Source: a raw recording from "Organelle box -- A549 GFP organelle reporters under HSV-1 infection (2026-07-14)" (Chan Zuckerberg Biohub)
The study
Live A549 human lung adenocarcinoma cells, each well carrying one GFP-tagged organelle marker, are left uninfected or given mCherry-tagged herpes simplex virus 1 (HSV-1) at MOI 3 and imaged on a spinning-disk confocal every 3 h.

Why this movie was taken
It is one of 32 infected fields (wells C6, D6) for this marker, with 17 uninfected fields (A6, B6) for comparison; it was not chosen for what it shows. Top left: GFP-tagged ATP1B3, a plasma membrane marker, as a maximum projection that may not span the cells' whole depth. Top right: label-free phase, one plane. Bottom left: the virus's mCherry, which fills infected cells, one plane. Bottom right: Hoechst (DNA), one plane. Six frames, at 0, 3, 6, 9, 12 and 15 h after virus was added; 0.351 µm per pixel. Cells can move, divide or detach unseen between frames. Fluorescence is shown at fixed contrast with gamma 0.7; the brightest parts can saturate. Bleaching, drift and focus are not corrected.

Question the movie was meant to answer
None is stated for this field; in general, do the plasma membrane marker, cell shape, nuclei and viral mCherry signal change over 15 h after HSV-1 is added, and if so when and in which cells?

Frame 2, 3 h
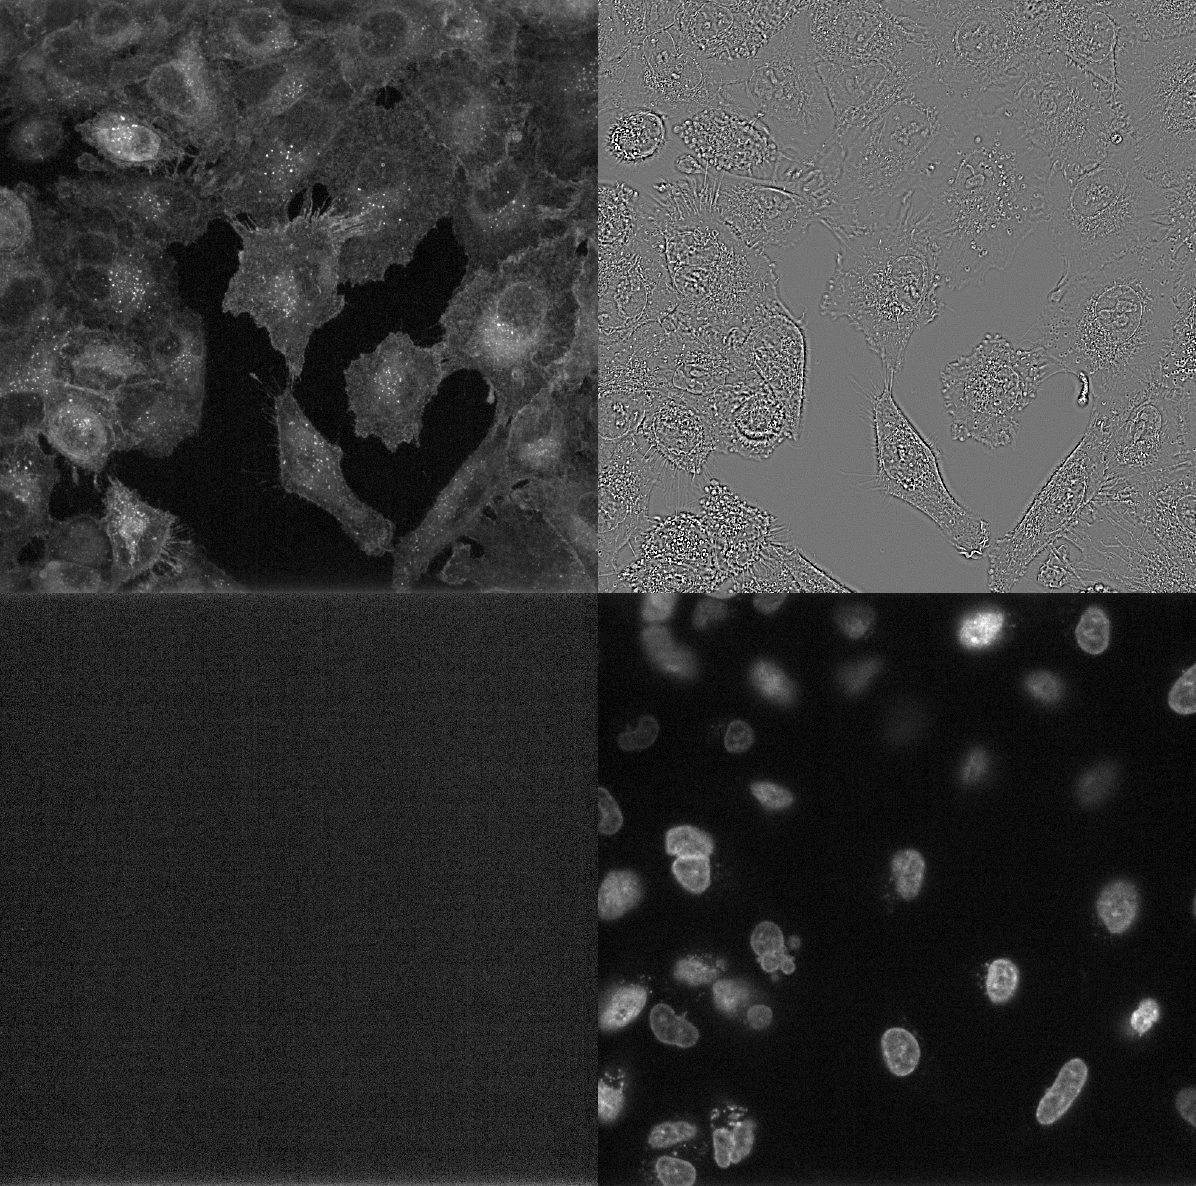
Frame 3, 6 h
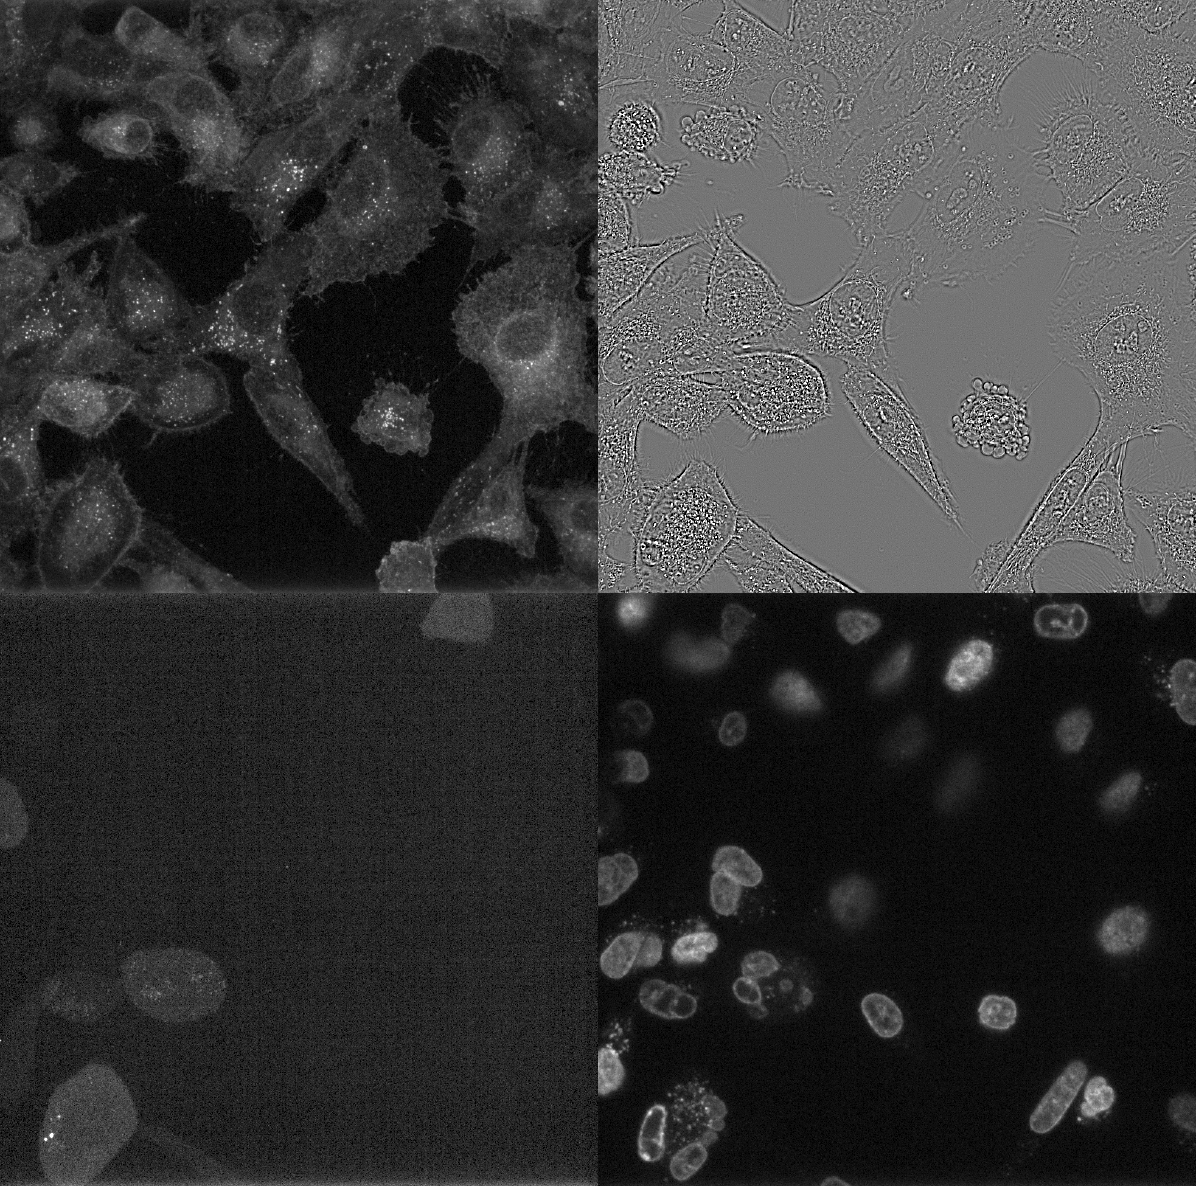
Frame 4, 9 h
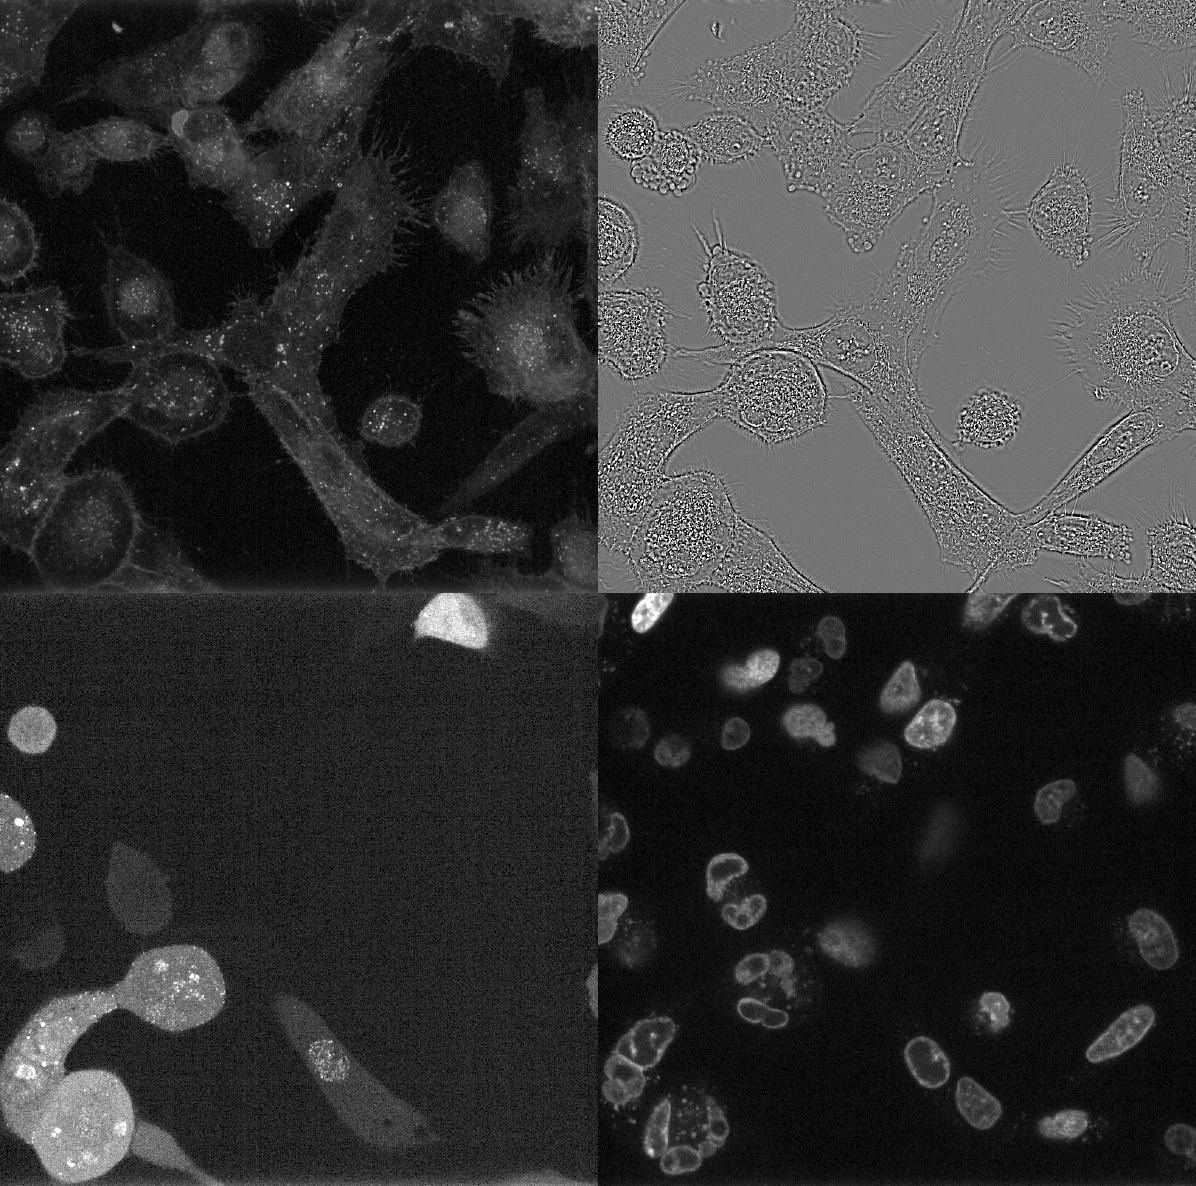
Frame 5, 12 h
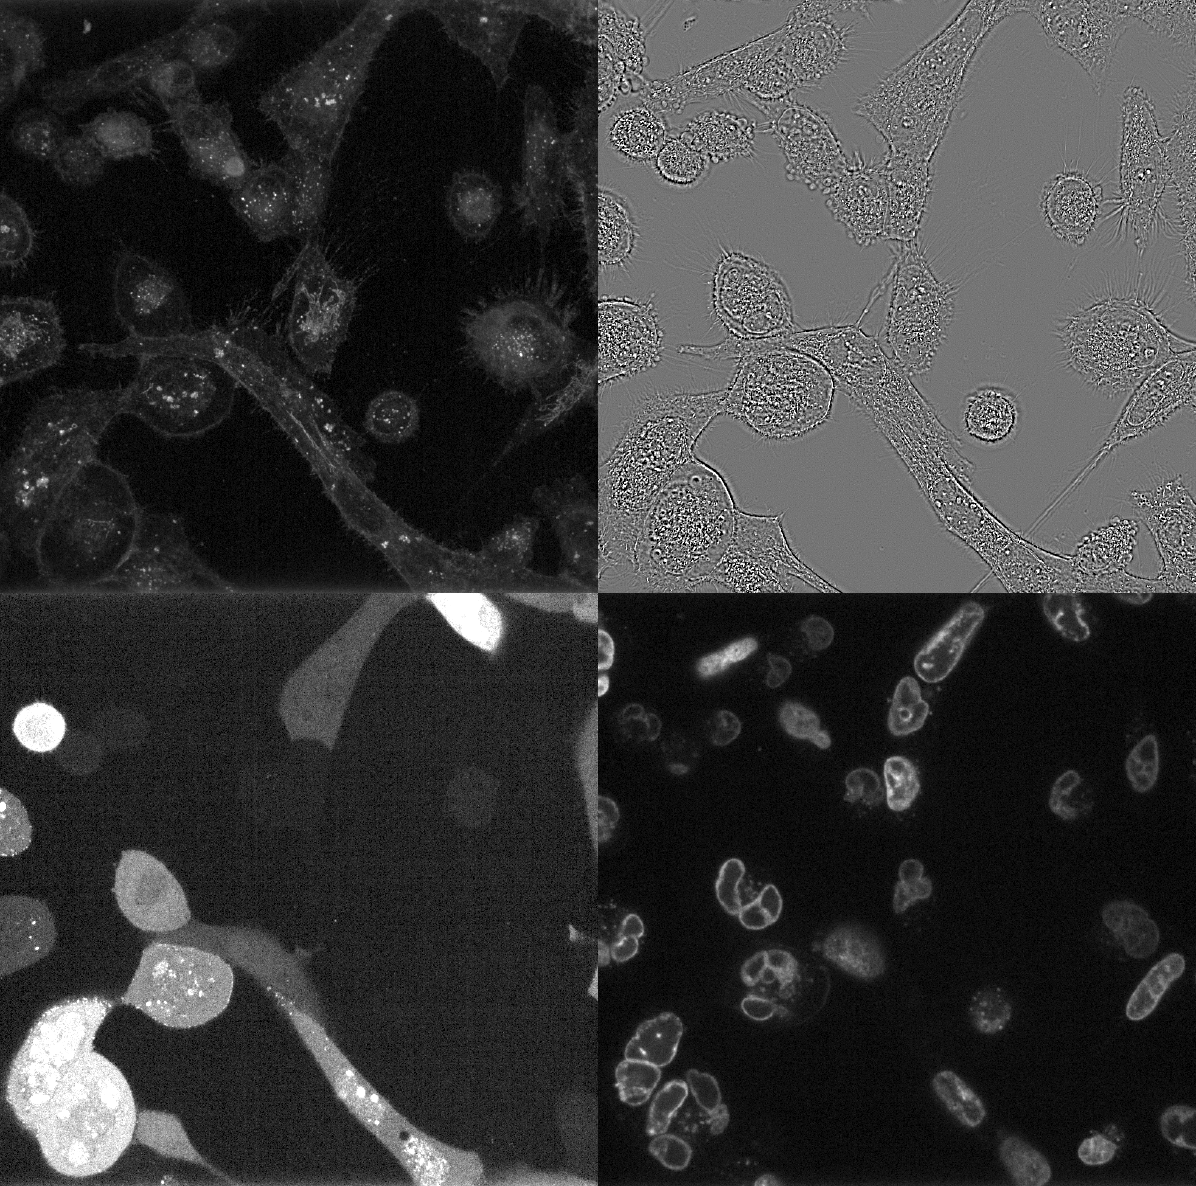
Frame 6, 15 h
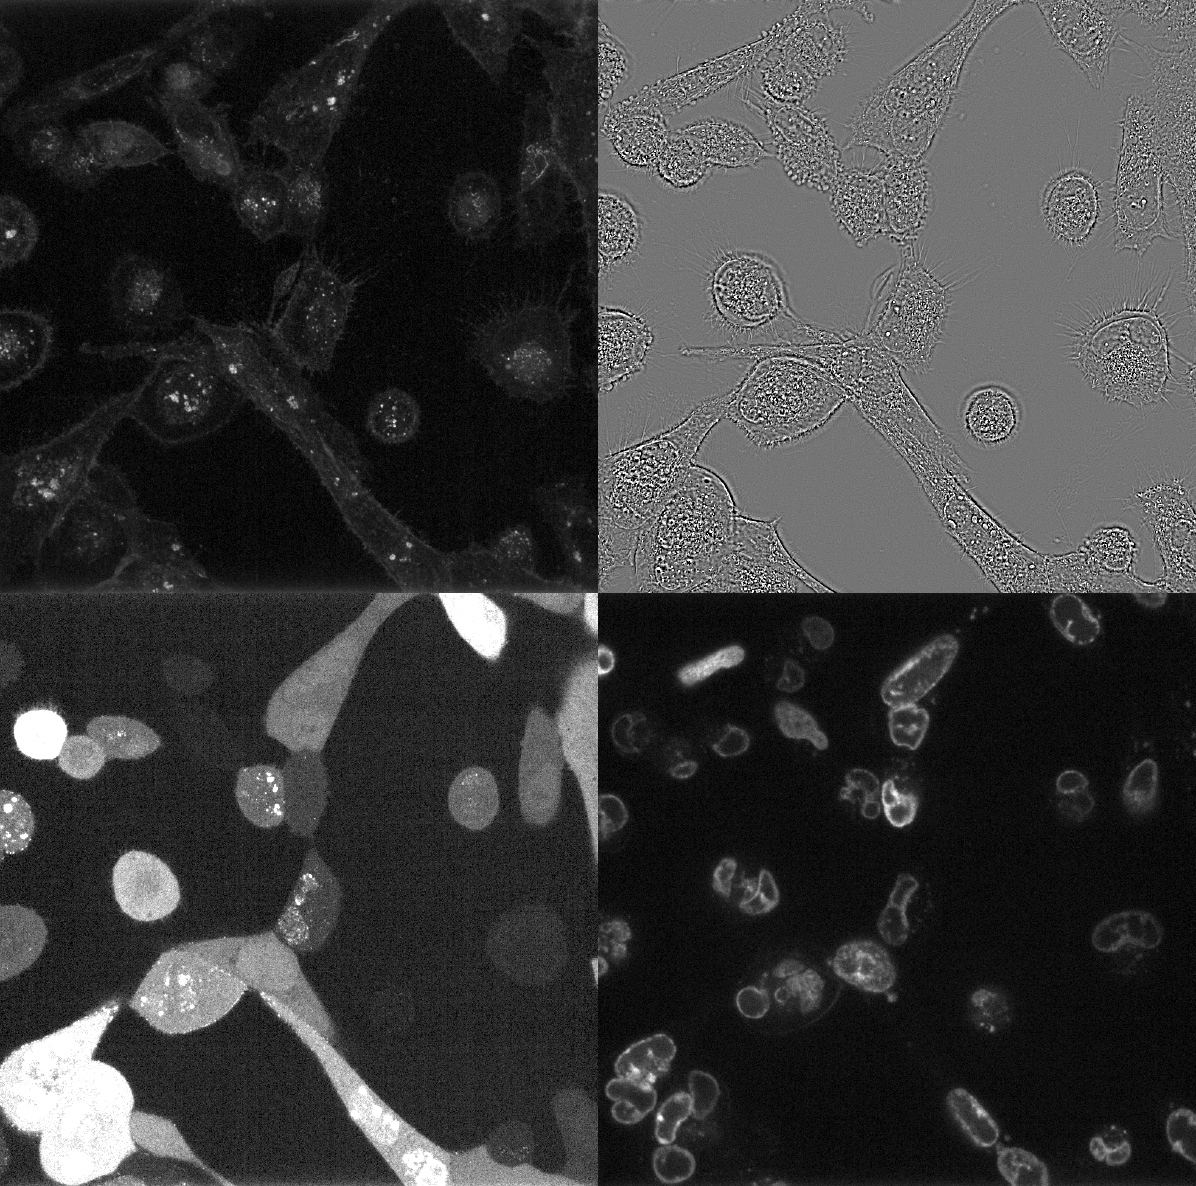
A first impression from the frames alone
Two nuclei in what looks like one cytoplasm run the viral nuclear programme out of step. Seen: at 9 h one nucleus is Hoechst-rimmed and full of fine mCherry speckles and the other is not. At 12 h one nucleus holds a few large patches and the other fine speckles. At 15 h both hold large patches. Established: HSV-1 replication compartments start small, then enlarge and merge. Inference: if the cytoplasm is shared, both nuclei see the same viral proteins, so the lag would have to come from each nucleus itself, such as when a genome arrived, how many arrived, or local chromatin silencing. That would make it a natural test of cis versus trans control of infection timing. Only one nucleus was seen here at 6 h, so two overlapping cells, or late fusion of an infected and a less advanced cell, remain possible.

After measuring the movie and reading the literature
Two nuclei, one infected outline, out of step
In one herpes-infected cell outline that went from one nucleus to two between 6 and 9 hours, possibly by fusing with a neighbour, one nucleus showed the viral pattern while the other, amid similar viral fluorescence, looked about one 3-hour frame behind.

The tests this claim needs cannot be run here: a 3D membrane stain to prove one cytoplasm, z-stacks of mCherry, frames between 6 and 9 h, and labelled viral genomes. My substitute border test did not discriminate from neighbour-border controls.

HSV-1 builds its compartments in the nucleus from proteins made in the cytoplasm, so nuclei sharing a cytoplasm might progress together. One cell may be an exception. It has one nucleus at 0, 3 and 6 h, with mCherry at background at 6 h. At 9 h its mCherry outline contains two. Nucleus A retains mCherry in many speckles (220 units) and its Hoechst is hollowed. Nucleus B is at cytoplasmic level (87), with no clear speckles and more even Hoechst. Three hand-placed cytoplasm sites read 82, 86 and 86, though automatic rings, which may run past the cell edge, give 70 and 83. At 12 h A has large patches and B finer speckles, while B holds at least as much mCherry (664 against 583): roughly a one-frame lag. At 15 h saturation prevents a firm statement about patches.

Could the imaging produce this? GFP is a projection, so a thin border could be hidden. mCherry is one plane, so B's puncta could lie elsewhere at 9 h; B's sharper Hoechst then than at 12 h speaks against it. No averaging is involved, and neither nucleus is saturated at 9 h.

The second nucleus may have come by fusion: a neighbour at the bottom edge at 6 h is no longer separate at 9 h. No frame shows a merger. Overlap remains the main rival, with GFP ridges of 0.19-0.29 beside the nuclei at 9 h and 0.70 in the gap at 12 h, where puncta lie.

If B joined late, its lag may simply be time since meeting viral proteins or genomes. That weakens the first reader's inference. Control by the nucleus or its genomes is allowed, not shown. Nor are the patches shown to be replication compartments: the tagged protein is not named, and mCherry in A does not consistently avoid Hoechst.

Counts: of 6 eye-chosen multinucleate candidates with puncta, 1 is clearly out of step, 1 (C6_7) weakly, 1 (C6_1) in step, 3 cannot be called. In an automated 9 h scan the other 11 pairs differ at most 1.32-fold, against 2.86 here. This is not a rate.

The nearest paper I opened, PMC5671993, reports onset differences above 3 h between cells. What remains new is one example within one apparent cytoplasm.

Deciding test: 3D imaging every 10-15 min with a membrane dye and labelled viral genomes.

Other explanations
1. Two overlapping or apposed cells with similar mCherry (about 25%). For: 3 h gaps; single mCherry plane; GFP ridges of 0.19-0.29 beside the nuclei at 9 h and 0.70 in the gap at 12 h; weak step test; overlaps occur in these fields. Against: matching hand-placed cytoplasm and low gap ridge (0.07) at 9 h.

2. Division without separation (about 8%). For: alike in area (243, 222 µm²) and Hoechst sum. Against: each sum (222k, 218k) is near the 6 h parent (249k), not half, but single-slice sums are not conserved.

3. Puncta of B lie outside the plane at 9 h (about 12%). For: mCherry is one slice. Against: B's Hoechst is sharper at 9 h than at 12 h, and Hoechst hollowing separates A from B independently. Not testable without a z-stack.

4. Patches are not replication compartments but, for example, capsid or protein assemblies. Compatible with all the above. The record does not name the tagged protein; mCherry/Hoechst correlation in A is -0.30 at 9 h but +0.17 at 12 h and +0.38 at 15 h, opposite to simple exclusion.

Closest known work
Nearest opened: PMC5671993 (passages). Time-lapse of mCherry-NLS HSV-1; onset of expression differs by more than 3 h between cells, and synchronised nuclear entry did not remove this. Same: live timing differences of about this size. Different: between cells; my searched terms binucleate, multinucleate and syncytia gave no match. Left as new: one example, within one apparent cytoplasm.

PMC5161387 (passages): by its abstract, expression correlates with the number of initiating genomes per cell. A candidate cause, per cell and not per nucleus; my terms matched only the reference list.

PMC7948757 (passages): four infection stages, high variation between single cells. Nothing on nuclei sharing a cytoplasm in the passages returned.

PMC6546242: replication-compartment review; only reference-list matches.

PMC13556964 (passages): HSV-1 syncytium review; nothing on nuclear timing in the passages returned.

PMC8537622, PMC8708767: betaherpesvirus/CMV syncytia; no matches to my terms.

PMC7733460 (abstract only): nuclei in muscle fibres differ in transcription; no virus.

From memory, not tested: de Bruyn Kops and Knipe (1994) on similar replication structures in sister nuclei; my search did not return it.

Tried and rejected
- Defocus for B at 9 h: disfavoured, not excluded.
- Saturation: none in A or B at 9 h; spoils 15 h.
- Step test for a hidden border: does not discriminate, see above. Its 'lower-left' track ran partly off the cell (mean 37), so it says nothing.
- GFP areas at 6 and 9 h in one channel: segmentation leaked across the field at every threshold. The 1,110 against 650 µm² comparison mixes channels, and mCherry area varies 946-1,184 with threshold; dropped as evidence.
- Failed ellipse run for B at 15 h, redone in a check. Merged 15 h masks and 12/15 h areas in a check not used.
- Automated scan of pairs with similar local mCherry, 9 h: focal pair 2.86-fold in nucleus/cytoplasm ratio; other 11 pairs 1.02-1.32. 12 h: 17 pairs, 1.01-1.19. 15 h: 19 pairs, 1.00-1.69 except one at 2.81 that looks like overlap by eye. Pairs share nuclei and include lobes or neighbours; the scan missed the focal pair after 9 h and the C6 pair, so its negatives are weak. Part of the 2.86 comes from the unequal rings (70, 83).
- Eye sheet of 12 chosen candidates: 10 look multinucleate in one outline, 2 are separate cells. Of the 10, 6 have nuclear puncta: 1 clearly out of step (this one), 1 weakly (C6_7), 1 in step (C6_1), 3 too lobed to call. The other 4 have no puncta. Not a random sample.

